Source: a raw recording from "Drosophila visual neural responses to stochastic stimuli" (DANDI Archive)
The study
The authors alter ion channel expression in single cell types of the fly motion-detection circuit and ask how the timing of excitatory and inhibitory signals bears on the speed tuning of the direction-selective T4 (light edges) and T5 (dark edges) cells.

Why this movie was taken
It is one of many recordings of neural activity in living flies during visual stimulation. This is a female control with no manipulation listed (CT1_GC6f_Lobula); other flies in the set carry RNAi against the calcium channel cacophony in CT1. Two-photon imaging (930 nm) targets lobula terminals of the inhibitory amacrine cell CT1, expressing GCaMP6f (brighter when calcium rises). One grey fluorescence panel; no structures are labelled. The clip covers 0 to 59.69 s in 195 frames, each averaging 4 raw frames (about 0.31 s), taken from raw frames 5069-5848 of 11577. Times assume 13 Hz; the series header says 3 Hz, taken to be an error. The stimulus during this clip is not stored, and scale is not recorded. Frames appear already motion-corrected, which can leave black margins and jumps; smoothing is 1 px and contrast is fixed. Horizontal stripes or uniform flicker are probably stray stimulus light. The excerpt was not chosen for its content and may be uneventful.

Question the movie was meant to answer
Does calcium in CT1 lobula terminals of a control fly change during a visual stimulus session, and if so where and with what time course?

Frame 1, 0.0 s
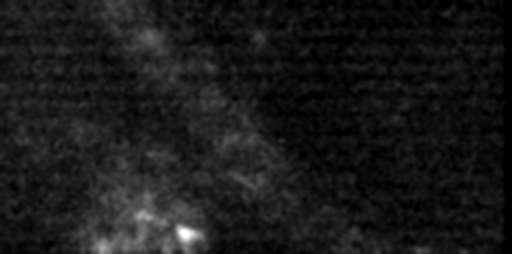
CT1 is a single inhibitory amacrine cell on each side of the fly brain, and it tiles the motion pathway with hundreds of small terminals, roughly one per visual column, in medulla layer 10 and lobula layer 1. Earlier work shows that thin neurites leave these terminals almost electrically isolated, so one cell can act as many local units. In the lobula, OFF-pathway neurons such as Tm1 and Tm9 excite the terminals when their point in space darkens. Voltage-gated channels, including cacophony, then admit calcium, and GABA release supplies T5 dendrites with the inhibition that helps make them direction selective. GCaMP6f reports that calcium, and with cacophony intact this fly sets the baseline for knockdown animals.

At the start most of the labelled arbor sits at low calcium or expresses little indicator: a faint oblique band, probably a layer of CT1 terminals, barely exceeds background. A separate cluster is brighter, with one compact spot far above its neighbours. That spot could be an active terminal, a thicker neurite rich in indicator, or autofluorescent tissue; a single frame cannot distinguish them. Only brightness that rises and falls in place would indicate calcium signalling, and the stimulus at this moment is unknown.

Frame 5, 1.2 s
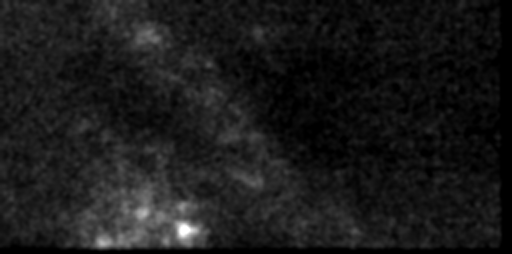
CT1's terminals show no calcium response that stands out over this second. The faint oblique band of presumed lobula terminals keeps its patchy pattern without a sustained rise, and the brightest spot in the neighbouring cluster stays bright throughout. GCaMP6f typically fades within several hundred milliseconds of a brief calcium pulse, so this persistence argues against a single short transient. Steady elevated calcium, a thicker indicator-filled process or autofluorescence would all fit, and because the spot is near the top of the display range, a modest modulation could be hidden.

The brain shifts slightly, as the growing blank margin shows. A thin streak crosses the cluster at 0.9 s only. It is probably a fine neurite, which sends so few photons in each sample that noise or slight movement can hide it, so its coming and going is not by itself a calcium signal. The striping stops at about 0.9 s while stray light stays on average about as bright, so the screen more likely changed its pattern than went dark. No clear CT1 response follows within the next third of a second.

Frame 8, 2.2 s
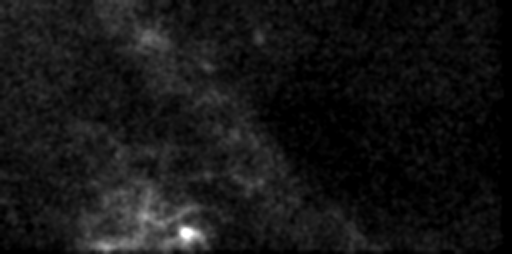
CT1's labelled arbor probably includes fine branching neurites inside the bright cluster, and I see no convincing calcium response. The rounded spots at 1.2 s blur by 1.8 s, and at 2.2 s thin processes meet at a branch point, one running toward the brightest spot. It follows the same course as the streak at 0.9 s, which favours a fixed neurite seen twice over calcium spreading along a new path. Each sample collects so few photons from such thin processes that noise and the brain's small sideways shift can redraw their outline; a change of depth is possible but not needed.

The branching suggests that this cluster contains neurites, perhaps thicker CT1 processes linking its terminals, although autofluorescent tracheae also branch. The brightest spot persists, and the oblique band of presumed terminals stays faint and patchy without a sustained rise, so its calcium shows no clear change.

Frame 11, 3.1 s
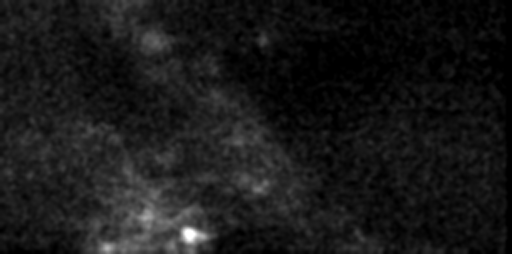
CT1's terminals still show no clear calcium response, and the cluster's fine branches behave like fixed neurites near the limit of detection. The thin process leading from the branch point toward the brightest spot blurs by 2.5 s, is lost among diffuse spots at 2.8 s, and is partly visible again at 3.1 s along the same path. Calcium would have to leave and re-enter the neurite within half a second to do this; sparse photons and small movements of the brain are simpler explanations. In head-fixed flies, muscle contractions and hemolymph pumping commonly move the brain, though neither can be identified here.

The presumed terminal band is equally changeable: a short curved neurite stands out near its lower part at 2.5 s, then only a small spot at 3.1 s. A local calcium rise could contribute to that spot, but one sample this close to the noise cannot establish it. The rounded swelling at the band's upper end and the brightest spot both persist, consistent with resting indicator or steady calcium.

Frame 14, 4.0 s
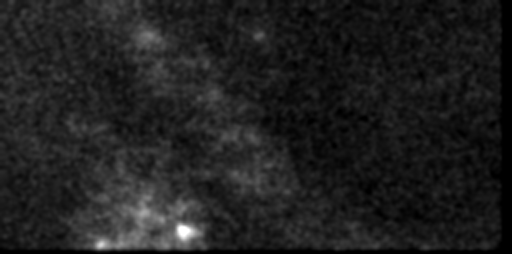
CT1's terminals still show no calcium response that can be told from noise and slight brain movement. The small spot low in the presumed terminal band at 3.1 s has spread into a faint diffuse patch by 3.4 s and does not return as a compact spot, so it gives little support for the local calcium rise I left open. In the neighbouring cluster, the thin process near the brightest spot blurs at 3.4 s, partly reappears at 3.7 s and breaks into patches at 4.0 s. It keeps the same course each time, as a fixed, weakly fluorescent neurite would; nothing spreads along it as a calcium signal might.

The brightening at 4.0 s includes tissue beyond the band with no visible arbor, where the signal rises by about half, so it is probably stray light rather than CT1 activity. The swelling at the band's upper end and the brightest spot persist, again consistent with resting indicator or steady calcium; brief responses in single terminals could go unseen.

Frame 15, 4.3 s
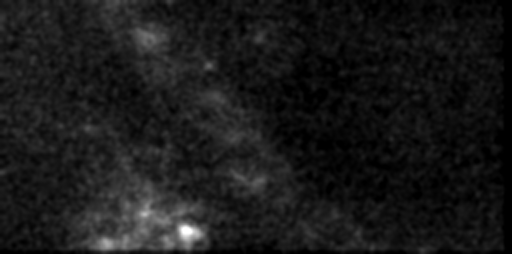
CT1's arbor looks sharper in this sample, with no separable calcium response. In the bright cluster, the patches at 4.0 s resolve into a small branch point with fine arms. Over the same third of a second, a short bent neurite becomes distinct in the lower part of the presumed terminal band, close to where the curved one stood out at 2.5 s. Stray light falls at the same time, even where no arbor is visible, and a darker background alone makes faint neurites easier to see. The bent neurite itself brightens only by about as much as noise allows, so calcium in it remains possible but unproven; a slight change of depth could also contribute.

A tiny spot also appears along the band below its upper swelling, but one sample cannot show a terminal responding. The brightest spot persists, so its calcium shows no clear change.

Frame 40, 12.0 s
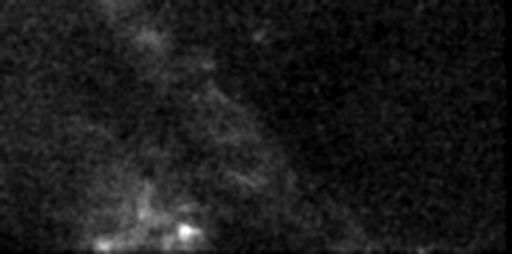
CT1's presumed lobula terminals show no sustained calcium rise over these eight seconds, even though what the fly sees probably changes twice. The horizontal striping is present from about 5.8 to 11.0 s. Average stray light is the same with it and without it, but once the stripes go the whole field flickers from sample to sample, as it did before they came. The screen therefore probably alternates between a steady display and a fluctuating one, and does not simply go dark. A fluctuating display should contain dark phases that excite Tm1 and Tm9, yet the band as a whole is no brighter afterwards. The upper swelling is about a tenth brighter than its neighbours in time at 11.1 s, just as the stripes end, but only for one sample and within its noise.

The cluster's branch point blurs at 5.5 s, reappears by 6.8 s and carries an upright arm at 12.0 s, while the bent neurite low in the band fades and re-forms. Their return in the same places supports fixed processes seen through sparse photons. The brightest spot shows no clear change.

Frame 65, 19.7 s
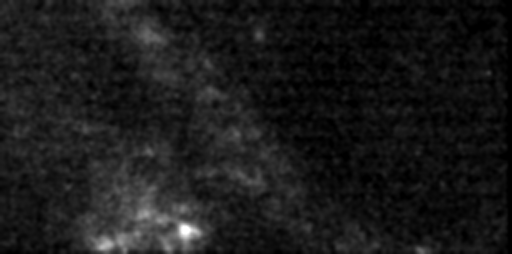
CT1's presumed terminals still show no sustained calcium rise, while more of the labelled arbor's wiring can be read. At 13.2 s the cluster resolves into a mesh of fine processes around the branch point: one curves toward the brightest spot, and a faint one crosses the dark gap to the bent neurite low in the band. Single samples soon lose most of this in noise, with traces of the crossing process again at 18.5 and 19.7 s, but averaging the samples around 13 s shows it plainly, so it is a real, fixed process. The bent neurite is therefore probably part of a connecting branch rather than a terminal, and cluster and band may belong to one CT1 arbor, though overlap of another labelled cell is not excluded.

Striping returns at about 16.1 s after five seconds without it, suggesting the screen became steady again, yet the band does not change. The upper swelling is briefly about a tenth brighter at 15.1 and 15.4 s, within its noise. The brightest spot persists, so its calcium shows no clear change.

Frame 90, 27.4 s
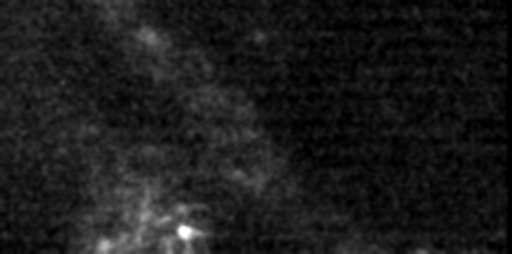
CT1's presumed lobula terminals still show no sustained calcium rise, and their arbor keeps the same layout. At 20.9 s the band looks slightly fuller along its middle and lower length, but with stray light removed it is within half a per cent of where it was at 19.7 s, well inside its usual scatter, so no shared terminal response is needed.

In the cluster, processes form a continuous V beside the brightest spot at 20.9 s, an upright arm at 22.2 s, an oblique process at 26.2 s and a small hooked process at 27.4 s. Averaged over these seconds they add up to one unchanging branched structure, so noise and slight movement probably decide which pieces a single sample shows. The process crossing the gap to the bent neurite leaves only a faint trace around 23.4 s but remains in the average.

Striping stops at about 21.2 s and returns at about 26.1 s, again after roughly five seconds. Flickering stray light fills the interval without stripes, and the band does not respond clearly at either change. Its upper swelling and the brightest spot persist, consistent with resting indicator or steady calcium.

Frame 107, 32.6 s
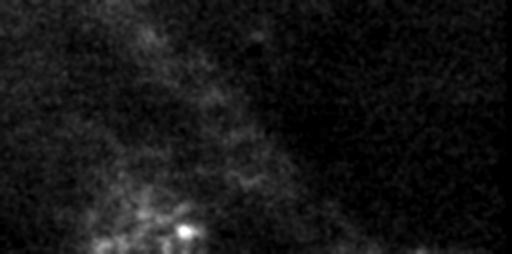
CT1's presumed lobula terminals again show no calcium rise that can be separated from noise. The bent neurite low in the band is indistinct at 28.3 s, re-forms as a small curved group of spots by 30.2 s, and stays recognisable through 32.6 s, while the cluster's processes are often blurred and sharpen only partly at 32.6 s. The two regions do not become clear together, so a single change of depth does not explain them; each is more simply a fixed process recorded with few photons. A slow local calcium change in the neurite cannot be excluded, but it changes outline more than brightness.

The band's upper swelling is somewhat fainter at 32.6 s, by about as much as its ordinary scatter. Striping continues until about 31.3 s and is then replaced by flickering stray light of similar average brightness, so the screen probably began to fluctuate and did not simply darken. The band as a whole gives no clear OFF-type rise afterwards. The brightest spot persists.

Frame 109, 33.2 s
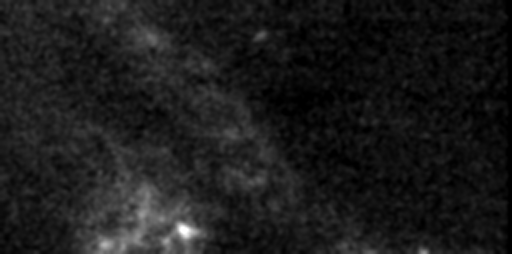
CT1's presumed terminals show no calcium rise here; single samples simply pick out different pieces of the same arbor. In the cluster, the upright arm is a more continuous process above the branch point by 33.2 s, while the short oblique process beside the brightest spot blurs. A faint process also runs from the cluster's upper edge away from the band, and averaging over these seconds shows it arching away as a real neurite, perhaps another branch of CT1. The bent neurite low in the band holds its outline until 32.9 s, then breaks into diffuse spots. None of this is calcium spreading through the arbor, because neighbouring processes change in opposite ways within a third of a second; sparse photons or a slight movement can account for it.

The band's upper swelling is compact and brighter again at 32.9 s, so the dimming at 32.6 s was not a lasting calcium fall. The brightest spot becomes wedge-shaped without a clear change in brightness, although near-saturation could hide a modest one.

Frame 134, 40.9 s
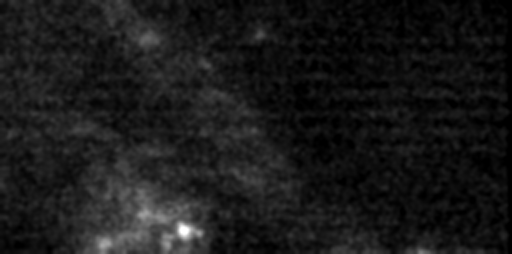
CT1's presumed lobula terminals show no calcium rise, and if anything the band fades a little over these seconds. The striping is absent until about 36.2 s and then returns, with average stray light unchanged but steadier, so the screen probably went from a fluctuating display to a steady one. A weak response would be unsurprising if that removed dark edges from view, because Tm1 and Tm9 excite these terminals mainly when light falls. The band and its upper swelling end several per cent dimmer than at 33.2 s while the cluster does not dim. Uniform bleaching would lower both, so a slow drift in depth or a small loss of resting calcium in the band would fit better.

The arbor keeps its layout. The cluster's upright arm looks shorter at 34.5 s while its branch point persists, and a short process above it is clear at 34.5 and 35.7 s but faint at 40.9 s. The neurite arching away from the band is lost in many single samples but remains in averages over these seconds. The brightest spot's wedge becomes a rounded spot with a small neighbour by 40.9 s, probably closely packed structures rather than new calcium entry.

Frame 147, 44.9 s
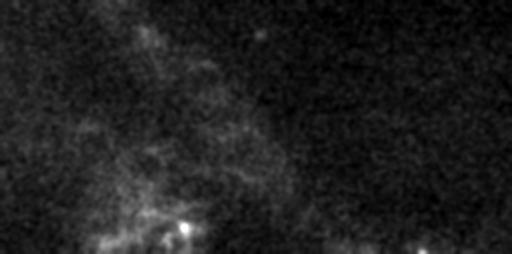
CT1's presumed lobula terminals show no lasting calcium rise after the display probably changes again. The striping ends at about 41.5 s and flickering stray light takes over, on average no dimmer than before, so the screen probably began to fluctuate and did not simply darken. Dark phases of such a display should drive Tm1 and Tm9 in the columns they reach. At 41.5 s the bent neurite low in the band becomes distinct, with fine processes around it and a thin curved one in the gap toward the cluster, but the band's brightness is then exactly at its local average. These outlines are thus fixed neurites that happened to show well, not an OFF response. The neurite blurs at 42.2 s, partly re-forms at 43.1 and 43.7 s and blurs again by 44.3 s.

In the cluster, a process arching from the branch point toward the brightest spot is clearest at 42.2 and 43.1 s, then softens. The brightest spot alternates between wedge and rounded shapes without clear dimming. Tissue without visible arbor also brightens at 43.1, 44.3 and 44.9 s, so a faint overall lift there is stray light rather than CT1 calcium.

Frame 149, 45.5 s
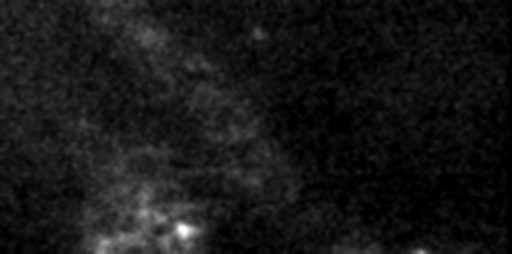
CT1's presumed lobula terminals show no calcium rise over this half second. In the cluster, the upright arm above the branch point re-forms by 45.2 s and remains at 45.5 s, while the process leading from the branch point toward the brightest spot breaks into separate spots. One neurite becoming clearer as its neighbour fragments is not how calcium spreading between them would look; with so few photons per sample, two fixed processes can appear to do this.

The band's upper swelling softens from 45.2 s, and a faint line crosses the gap toward the low part of the band at 45.2 and 45.5 s. It lies where averaging over these seconds shows the connecting neurite, so part of it is probably that process, although single samples remain close to the noise.

Tissue without visible arbor also dims by half between 45.2 and 45.5 s as stray light falls, so the slightly darker band need not mean falling calcium. The brightest spot persists, changing from rounded to wedge-shaped as before.

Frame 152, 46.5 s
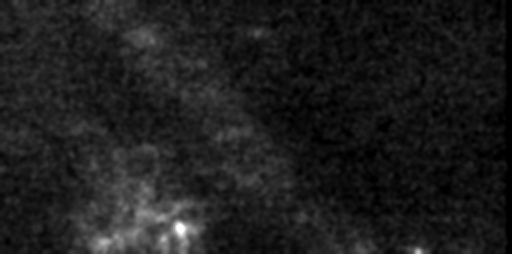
CT1's presumed lobula terminals show no sustained calcium rise over this second, and the labelled branches keep their places. In the cluster, the upright arm is a narrow process at 45.8 s, widens toward its base at 46.2 s and breaks into patches by 46.5 s. Meanwhile, an isolated spot above the brightest one joins the branch point as a short oblique process by 46.5 s. A faint arched outline also emerges farther up the cluster, where averaged samples show fine neurites curving. The image shifts slightly sideways over this second, and together with sparse photons this can redraw thin outlines; calcium passing between processes is not needed.

Low in the band, the bent neurite forms a brief oblique streak at 45.8 s, then blurs. A patch below the upper swelling shrinks and is lost by 46.5 s, but a single faint patch is within the noise. The line across the gap at 45.5 s is not distinct in these samples, which says little, because the connecting neurite is often too faint to see in one sample. The brightest spot remains compact, without clear dimming.

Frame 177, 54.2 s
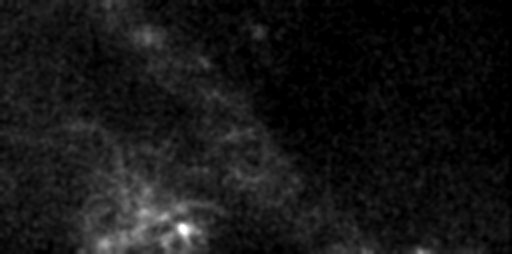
CT1's presumed lobula terminals still show no sustained calcium rise, while a link between cluster and band is seen unusually well. At 50.5 s a thin, gently arched process crosses the gap and meets the bent neurite low in the band. Averaging the five seconds around it shows the same process, and so does the average of the following seconds without stripes, so it is a real neurite rather than a stripe; the straighter line at 51.7 s continues beyond the band and probably is one. The averages show that cluster and band are joined, though they cannot prove that both belong to CT1.

By 54.2 s this path has mostly faded from single samples, while a fine process arches from above the brightest spot into the gap and a faint loop appears on the cluster's far side. Striping begins near 47 s and ends at about 51.7 s, when flickering stray light of similar average brightness replaces it. The screen therefore probably changed from steady to fluctuating, yet the band gives no clear OFF response. The background at 54.2 s is one of the flicker's darkest moments, which makes faint neurites easier to see. The brightest spot persists.

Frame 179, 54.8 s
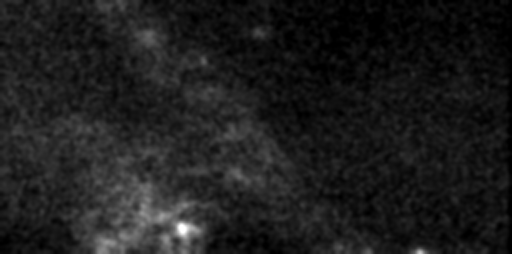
CT1's presumed lobula terminals show no lasting calcium rise over this half second. In the cluster, the fine arch and the loop on its far side are blurred by 54.5 s, while the branch point re-forms by 54.8 s with a short upright arm and an oblique process reaching above the brightest spot. This V has appeared repeatedly in the same place, and averages over several seconds always contain it, so it is a fixed, indicator-filled branch; the loop, seen clearly only once, remains uncertain.

The band's upper swelling looks slightly fuller at 54.5 s and dimmer at 54.8 s, a change of about 5%, which is its ordinary scatter, so it cannot be read as a calcium rise. Low in the band, the bent neurite shrinks to a short streak. Tissue without visible arbor more than doubles in brightness at 54.8 s, so the flickering screen rather than CT1 activity lifts the whole field and veils the finest processes. The brightest spot persists.

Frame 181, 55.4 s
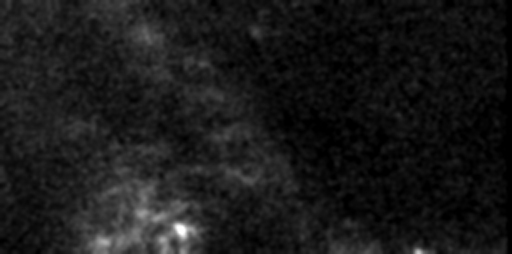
CT1's presumed lobula terminals show no lasting calcium rise over this half second. The middle and lower band looks fuller at 55.1 s, with a faint curved outline along its outer edge, and this has mostly faded by 55.4 s. The same rise and fall occurs in tissue without visible arbor, and once that stray light is removed the band is as bright at 55.4 s as at 55.1 s, so a shared calcium rise is not supported. The cluster's oblique process blurs at 55.1 s and re-forms by 55.4 s, while the bent neurite low in the band goes from scattered spots to a small hook, as faint fixed processes do when the light over them changes.

At 55.4 s a thin, gently arched process again crosses the gap to meet that neurite, much as at 50.5 s. No striping is present this time, which adds to the evidence for a real link between cluster and band, though not that both belong to CT1. The upper swelling softens, and the brightest spot persists.

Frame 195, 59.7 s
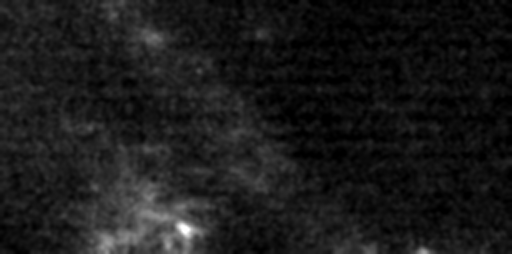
CT1's presumed lobula terminals end the clip without a calcium rise that can be separated from noise. The band looks smoother at 57.5 and 59.1 s, but with stray light removed it is not brighter in those samples: it sits at its local average at 57.5 s and slightly below it at 59.1 s. The bent neurite is blurred in both and distinct between them at 58.2 s, so smoothness reflects a lost outline rather than terminals responding together. Striping returns at about 57 s, suggesting a steady display again, with no clear response following it.

In the cluster, the process beyond the branch point forms a zigzag at 58.2 s and a straighter path toward the brightest spot at 59.7 s, two partial views of the same branch. The arch across the gap is still faintly visible at 56.0 s; the segment at 59.7 s could be striping. The brightest spot persists but is about 7% dimmer than in the first ten seconds. The band's upper swelling has faded similarly while most of the cluster has not, as slow drift in depth or a small loss of resting calcium would produce. Noise hides any small CT1 response over this minute, so its absence cannot be concluded.

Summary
CT1 is an inhibitory amacrine cell whose lobula terminals, known from other work to be nearly independent electrically, receive OFF input from Tm1 and Tm9 (PMC6338461, PMC7069908). Calcium entering them promotes GABA release onto T5, and GCaMP6f should report it as brightening in place. Here the presumed terminal band stayed faint and patchy from 0 to 59.7 s, with no sustained rise. Striping alternated about every five seconds with flickering stray light of the same average brightness: stripes ended near 0.9, 11.0, 21.2, 31.3, 41.5 and 51.7 s. Two other control flies show the same cycle, so it is probably a steady display alternating with a fluctuating stimulus. The neighbouring cluster's branch point and fine arms came and went in single samples, but averages of each five-second block show the same layout, so they are fixed neurites near the photon limit; small movements add to this. The upper swelling and the brightest spot faded by about 7 to 8% over the minute, while most of the cluster did not. Low calcium, weak drive, poor expression or drift could explain the quiet band.

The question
This movie shows no clear calcium change, but does not rule one out. Averaged over the six cycles, the whole band differs by only 0.6 ± 1.3% (mean and standard error) between flickering and striped periods; a 5% change, or a brief 20% rise locked to each switch, would have shown. The band is not measurably brighter at 41.5, 55.1, 57.5 or 59.1 s. A weak candidate is the upper swelling, a few per cent brighter on average in the second after stripes end, but not in every cycle and barely beyond chance. A single brief rise of about 50% in one mid-band terminal would usually stand out and none does; smaller or unsynchronised responses would be missed. Terminals respond to their own point in space, so such responses are plausible. Without the stimulus record, I cannot tell whether CT1 failed to respond or was not effectively driven.

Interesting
First, the brightest spot persists for a minute, fading slightly. It could be a thick CT1 neurite rich in indicator, a steadily calcium-loaded process, or autofluorescent tissue. I am confident it persists, not what it is. Lower-gain imaging, a calcium-insensitive CT1 marker and flies without GCaMP would separate these.

Second, a thin process joins cluster and band. Single samples show it best at 13.2, 50.5 and 55.4 s, but averages show it throughout, with or without striping, and another neurite arches away from the cluster. I am confident the link exists; whether both parts belong to CT1 is uncertain. If so, it is the kind of thin connection that matters for CT1's electrical isolation. A z-stack with sparse CT1 labelling would test it.

Third, a spot beyond the band's lower end, at the edge of the imaged tissue, is distinct by 18.5 s and on average two to three times brighter late in the clip than early. Sideways movement explains part of this, yet it also brightens among samples with matching position, so drift in depth or slowly rising calcium could contribute; my confidence in calcium is low. Recentring the field, adding a reference marker and repeating OFF flashes would tell.

